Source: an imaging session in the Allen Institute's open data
# A motor cortex neuron that fell quiet when it was needed

At rest, one neuron in this mouse's motor cortex was by far the busiest of the 22 being watched. It was given control of a water spout: the more it fired, the faster the spout came. During the task its time spent active dropped from 39% to 4%, while the typical cell around it went from 4% to 13%. It never recovered, and the mouse earned water on only 28 of 105 completed trials.

The failure exposed something else. With the neuron mostly silent, measurement noise kept nudging the spout forward at moments the brain had not chosen. About half of the other cells answered these half-millimetre nudges. The circuit was registering the spout's steps, although most of them said little about the neuron that was supposed to move it.

## The circuit and the task

Layer 2/3 of primary motor cortex combines input from sensory cortex, thalamus and frontal areas, and passes it to the deeper layers that project to the brainstem and spinal cord. A brain–computer interface tests how finely an animal can steer this network, because reward depends on one chosen cell, the conditioned neuron. In published work with this task, that cell is chosen to be active but only weakly driven by the trial's start. Mice improve within tens of trials. On average the conditioned neuron's activity roughly doubles by trial 40, while most other cells change little (Daie et al., 2026, bioRxiv preprint).

Here the animal was a five-month-old, head-fixed female whose excitatory neurons made the calcium indicator GCaMP6s. Cells about 125 µm deep were imaged 19 times a second, for nearly four minutes of rest and later for 26 minutes of the task. The 21 other cells, called neighbours below, were hand-picked from the same 0.8 mm field. A cell counts as active when its smoothed fluorescence is more than four noise standard deviations above baseline. Response sizes are percentages of baseline fluorescence.

Each trial began with a sound and the spout withdrawn. Fluorescence above a threshold advanced the spout in steps of 0.55 mm. Eleven steps within 10 s brought it to the reward position, where a lick released water. The mouse clearly knew this part. It collected water a median of 0.1 s after the spout arrived, and it licked the spout on 16 of the 19 misses that ended one or two steps short.

Unusually, every trial ended with a pulse of blue light, typically 2.4 s long. The cells could not be measured during it or for just over a second afterwards. The records do not say what the light was meant to act on. All measurements below come from this one session in one mouse.

## 1. The conditioned neuron and its neighbours moved in opposite directions

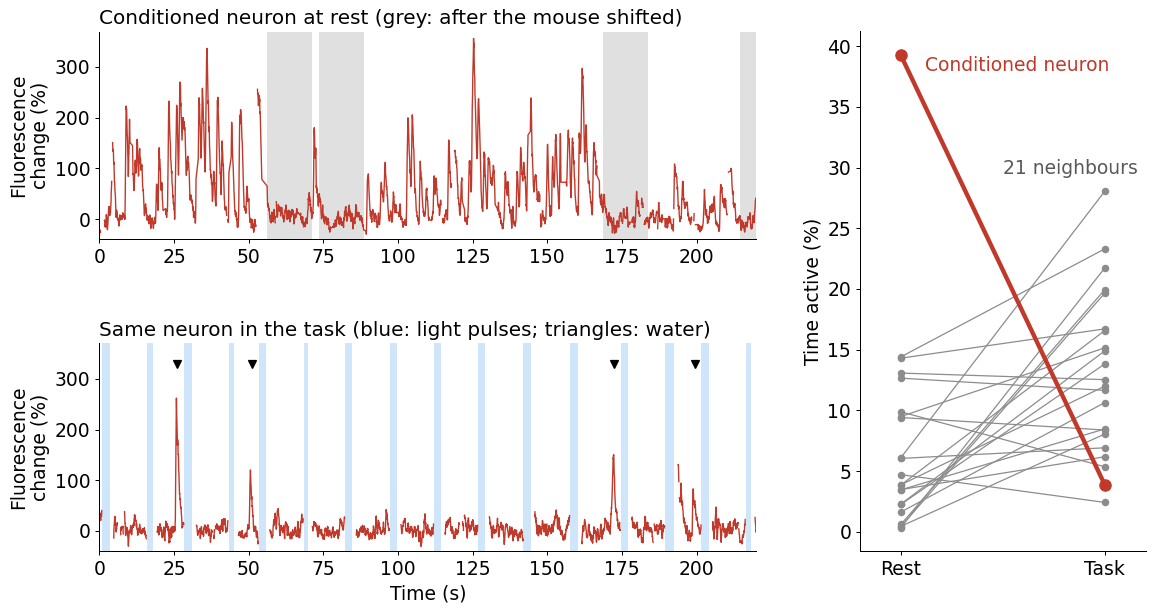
At rest the conditioned neuron produced about 21 calcium transients a minute, each presumably a burst of spikes. In the task it produced about 4, and their median size halved, from 140% to 69%. It went from the most active of the 22 cells to the second least active. No stretch of the task as long as the rest recording had it active more than about 7% of the time.

Sixteen of the 21 neighbours became more active in the task, and eleven more than doubled their active time. None fell by more than about half, against the conditioned neuron's tenfold drop. Some of the neighbours' rise may reflect how they were picked, but it rules out a general silencing of the cortex.

The cell had not slipped out of focus. Its baseline brightness fell by only 10%, the estimated imaging depth held steady, and it could still produce a burst of about 260%. The threshold was not too high for its resting habits either. Allowing for the dimming, about three quarters of 10 s stretches of rest would have supplied more above-threshold signal than nine out of ten rewarded trials did. Had the neuron simply carried on as before, the task would probably have been easy.

## 2. A similar silence appeared at rest, after the mouse seemed to stir

The rest period offers a clue to the cause. Four times, the brain shifted under the microscope and a group of neighbours fired together, most likely because the mouse moved. The conditioned neuron fired around the start of each episode and then stopped. From 3 to 18 s after these onsets it was active 3% of the time, close to its level in the task, against 51% for the remainder of rest. The episodes were picked by eye, but the lull remained when they were defined by brain motion alone (p = 0.02).

The simplest reading is that this neuron fires during undisturbed quiet and is held down for many seconds after the animal is roused. A task with sounds, light pulses and a moving spout would keep it down continuously. There is a precedent in layer 5B of mouse motor cortex. Movement damps the slow voltage swings that make some neurons fire at rest, while noradrenaline-dependent excitation drives others harder (Schiemann et al., 2015, Cell Reports). Whether that mechanism applies to this superficial cell is a guess.

The evidence has limits. The neuron was already quiet before two of the four episodes, and no pupil or body measurements were available. Its firing at their onsets shows that movement does not simply switch it off. It was also down to 11% active in the last 50 s of rest, so its decline may have begun before the task. A cell chosen for being busy will tend to look less busy later, although a tenfold drop sustained for 26 minutes is a lot to put down to that.

## 3. Rare bursts won the water, and learning was uncertain

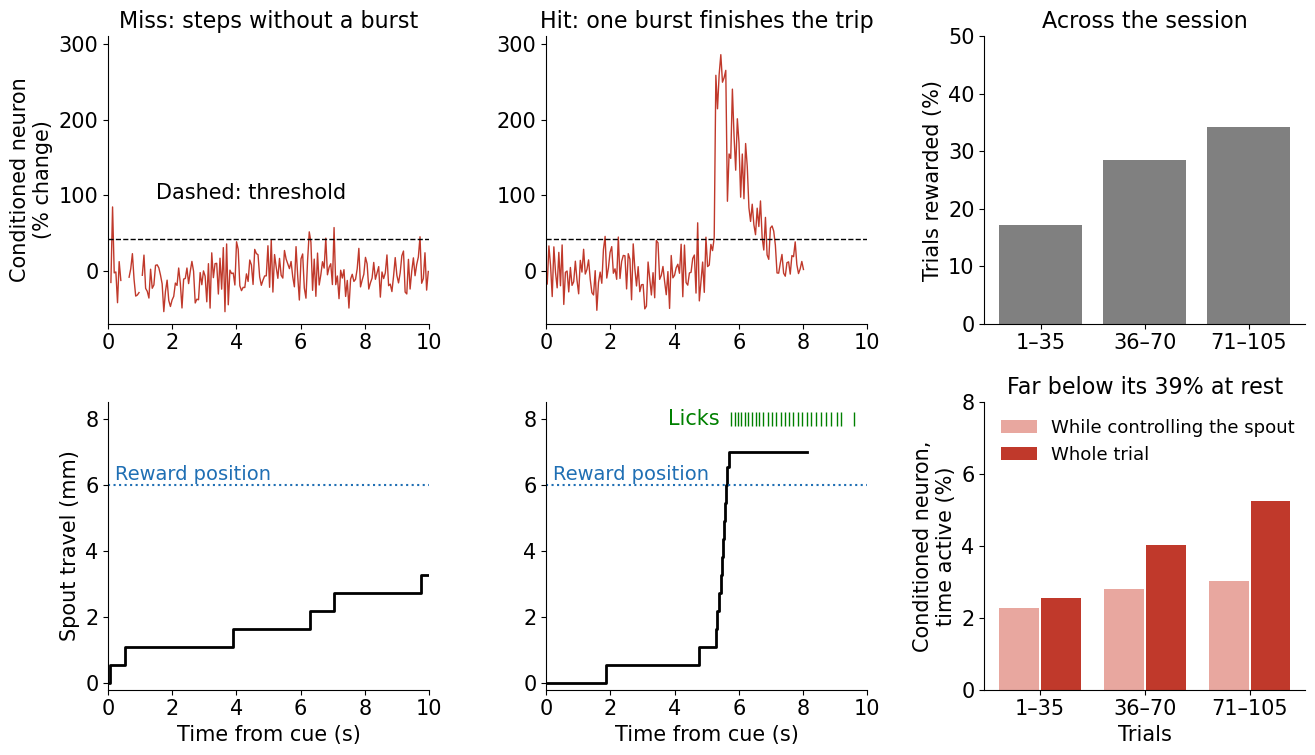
When the neuron did fire, it mattered, as the task's rule dictates. Of 42 trials in which it became active, 25 were rewarded, against 3 of the other 63. Twenty of the 28 rewards came straight after a burst, which typically drove the spout nine or ten steps in the last 1.5 s.

Most steps had a different origin. The threshold sat only 33–55% above baseline, while the cell's signal fluctuated by about 22% from one image to the next. Single noisy images therefore crossed it often. Of 825 steps, 66% had no detectable activity in the neuron within half a second, or 56% by a looser criterion. Some may reflect single spikes too small to resolve, and about one step in ten had no recorded threshold crossing. On the median missed trial the spout still crept six steps, more than halfway to the mouse.

Rewards rose from 6 to 10 to 12 across successive blocks of 35 trials, and those following a burst from 4 to 7 to 9. The overall trend was not significant (p = 0.18), however, and the experimenters were lowering the threshold as the session went on. While it controlled the spout, the neuron was active only 2–3% of the time in every block. That period ends when the spout arrives, which cuts winning bursts short. Over whole trials, including drinking and the pause before the next cue, its active time doubled, from 2.5% to 4.0% to 5.3%. With so few bursts, this too could be chance (p = 0.1). Slow learning is neither shown nor excluded.

The bursts seemed detached from the sampled network. They were scattered through the trial, and no neighbour reliably rose in the second before them. The other cells predicted 6% of the neuron's variance on held-out trials, the lowest of any cell (median for neighbours, 21%), though its sparse firing contributes to that. If the mouse had a reliable action that recruited this neuron, the 21 neighbours did not reveal it.

## 4. Half of the neighbours answered a single accidental step

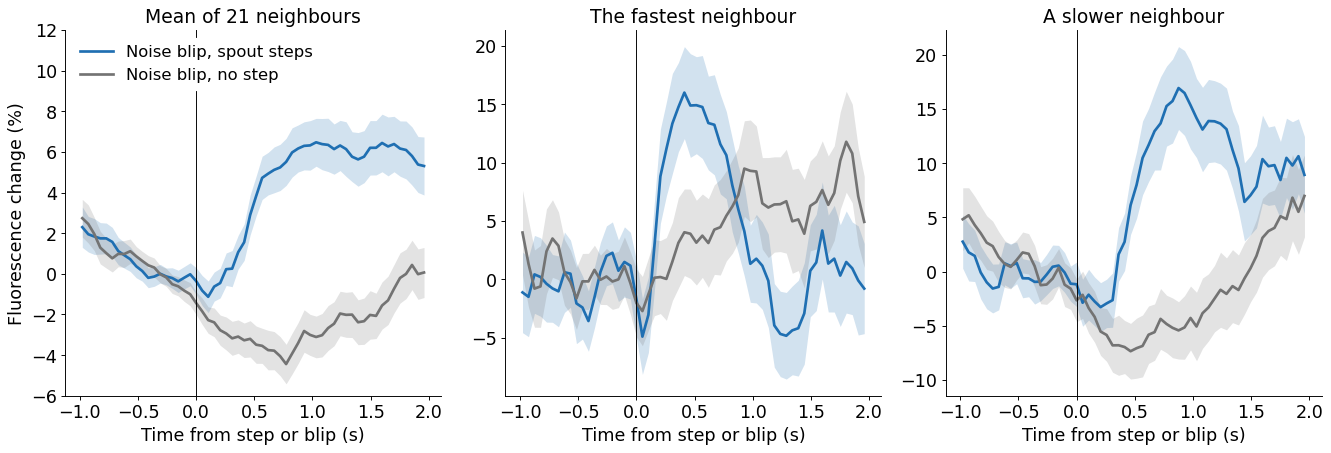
In a working interface, neural activity and spout movement cause each other, and the two directions are hard to separate. The accidental steps break that loop. There were 187 that followed at least a second of spout stillness, with no burst in the conditioned neuron and no licks nearby.

Between 0.25 and 1 s after such a step, the neighbours' mean fluorescence rose by 3.8%. After 218 slightly smaller noise blips that did not move the spout, it fell by 3.6%, continuing its decay from earlier activity. The difference was 7.4 percentage points (95% interval, 5.2 to 9.7), and as large when no further step followed within a second. Eleven of the 21 neighbours responded significantly compared with matched moments in the trial, all with increases. The pattern of strong and weak responders repeated between odd and even trials (correlation 0.75).

The response unfolded slowly. The population reached half its peak at about 0.5 s, and the eleven responders did so between 0.3 and 1 s. One further cell reached half its peak in 0.2 s and was back at baseline within about a second. These different time courses argue against a single shared background glow. A few cells dipped for an instant at the step, probably from vibration. The brain also shifted slightly afterwards, and larger shifts went with larger responses (correlation 0.28), but three quarters of the rise remained after allowing for this.

The cells reported that the spout had moved more clearly than where it was. Once elapsed time and recent steps were accounted for, only one neighbour depended significantly on spout position, though position and time are hard to separate. The mean step response also grew across the three blocks, from 1.8% to 3.3% to 6.0%. That trend is weak (p = 0.03) and was not predicted.

The likely route is touch or sound. In the published apparatus, a pole on the spout gives feedback through the whiskers (Daie et al., 2026). The fastest cell could be receiving that input fairly directly, while the slower ones may reflect the mouse's reaction, such as whisking or readying its tongue.

The conditioned neuron rose by at most 2–3% after these steps, which were chosen to exclude its bursts. Nor were its bursts clearly more likely after steps in general, so there was no sign that one step provoked the next. The fastest step responder was, curiously, its only strong partner at rest (correlation 0.38). In the task that partner stayed just as active, and their correlation fell to 0.08 as the conditioned neuron went quiet.

## 5. Approach and drinking recruited cells in a rough order

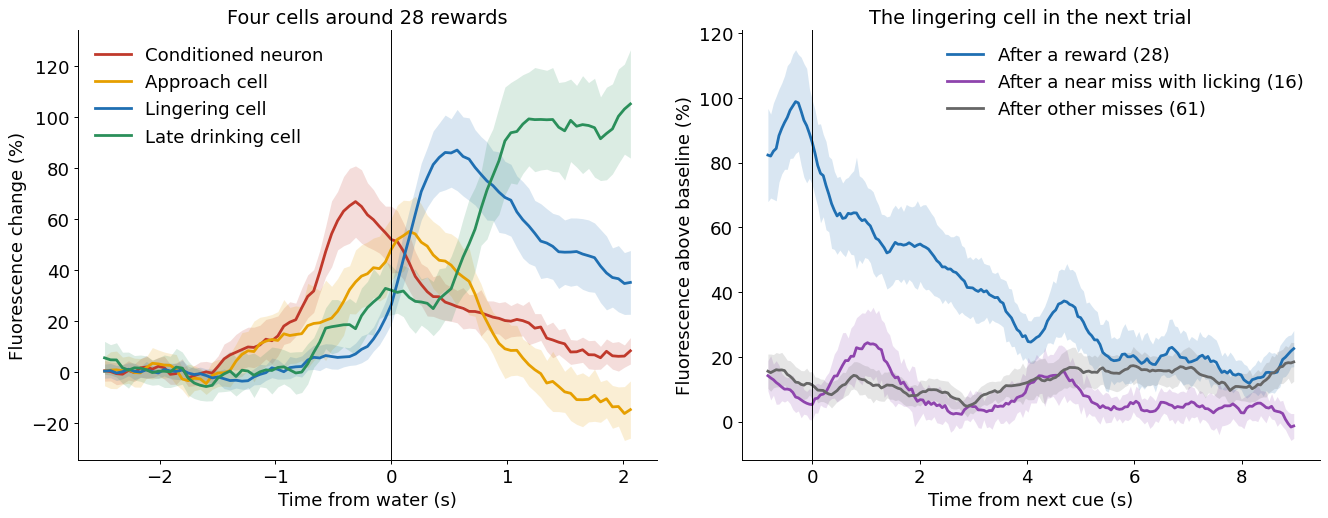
The conditioned neuron peaked 0.3 s before water, as the task's rule requires. Three neighbours rose in the last 0.4 s before the tongue first touched the spout, while the spout was closing in and the mouse was presumably starting to reach. One of them, the approach cell in the figure, peaked 0.15 s after water and fell back while the mouse was still licking about eight times a second. The figure's lingering cell peaked at 0.6 s. A late cell made its main rise at about 0.7 s and remained near 100% until the light pulse hid it.

In all, seven neighbours were significantly raised during drinking and two were lowered. Among the ten neighbours with the largest rises, the order of peaks repeated only moderately between halves of the rewards (rank correlation about 0.55). The approach cell responded on half of the rewards, and the two later cells on about three quarters. Licking continued throughout, so these cells cannot all be tracking the tongue's rhythm. They may mark different phases of the act: reaching, first contact and sustained drinking.

Water itself was not always needed. The most strongly driven neighbour rose by 83% after rewards and by 100% in six bouts of unrewarded licking. Six bouts were too few to establish any cell's immediate response as specific to water.

## 6. A reward echoed into the next trial

The next cue came about 7 s after water, on the far side of the light pulse, but typically only 2 s after the last lick. The circuit had not reset by then. Just before that cue, two neighbours were more active after a reward than after a miss, and seven were less active. The population distinguished the previous outcome on held-out trials with a score of 0.92, where 0.5 is chance and 1 is perfect. The score fell to 0.74 at 1–3 s into the new trial, was marginal at 3–6 s, and then reached chance.

The lingering cell carried the longest trace of reward. Before the cue it stood 93% above baseline after rewards and 14% after misses. At 3–6 s into the new trial, some 10–13 s after the water, the values were still 31% and 12%. This implies renewed firing, because its first response was already fading 2 s after water, and its quicker transients lost two thirds of their height within a second.

Brief licking was not enough to produce it. After 16 near misses with licking the cell stood at only 12%, though those trials had far fewer licks than rewarded ones (median 10 against 35). After rewards it was still at 88% when the last lick had come more than 2 s before the cue. Allowing for brain motion barely changed the effect.

Near misses left their own mark. After them, the neighbour most strongly driven by licking stood 230% above baseline before the cue, against 43% after rewards and 7% after other misses. The mouse may still have been reaching for the spout.

The lingering cell is probably not a pure reward cell. It fired in all four presumed movement episodes at rest, with no water on offer. Its immediate response was 84% when a burst had rushed the spout in, but 4% on the eight rewards reached without a final burst, a contrast noticed only after the fact. It may follow a vigorous movement or a change of posture that comes with sudden arrival and again after drinking. Reward responses in mouse motor cortex are known to differ between cell types and to change with experience (Lee et al., 2022, eLife), and this session cannot separate a memory of reward from its bodily aftermath.

Whatever it represents, the trace brought no visible benefit. The conditioned neuron was no more active after rewards, and 14% of trials after a reward succeeded, against 32% after a miss, a gap that could be chance.

## 7. The blue light left no detectable after-effect

The pulses filled 16% of the session, and their length was adjusted to keep that share steady. On 60 misses without licking, mean fluorescence about 1.5 s after the light was within 2% of its level just before it. No cell changed significantly, although changes of about 10% could have been missed. The conditioned neuron was already subdued, at 10% active, on the first trial, though a brief light test had preceded the task.

The light therefore did not leave these cells strongly excited or silenced from trial to trial. An effect during the pulse, or a slower one, remains possible. Blue light on a similar schedule, on for 20% of the time, has been used to switch on an inhibitor of the plasticity enzyme CaMKII in visual cortex (Widmer et al., 2022, eLife). This mouse had received brain injections whose contents are not recorded, so an attempt to block plasticity is a reasonable guess. With no light-free trials, the neuron's silence and the poor performance can be neither blamed on the light nor cleared of it.

## What this circuit suggests

This patch of cortex was engaged. Its cells registered half-millimetre movements of the spout, peaked at different moments of drinking and carried the last outcome into the next attempt. The one cell that could earn water took little part in any of this, perhaps partly because of how it was chosen.

A plausible account is that two things worked against learning. The conditioned neuron fired best in a quiet state that the task may have abolished, leaving few bursts to reinforce. Meanwhile, the feedback reaching the circuit mostly signalled progress that the neuron had not made. One session cannot prove either cause. It does show that a neuron's firing at rest can be a poor guide to what it will offer once the animal is at work.

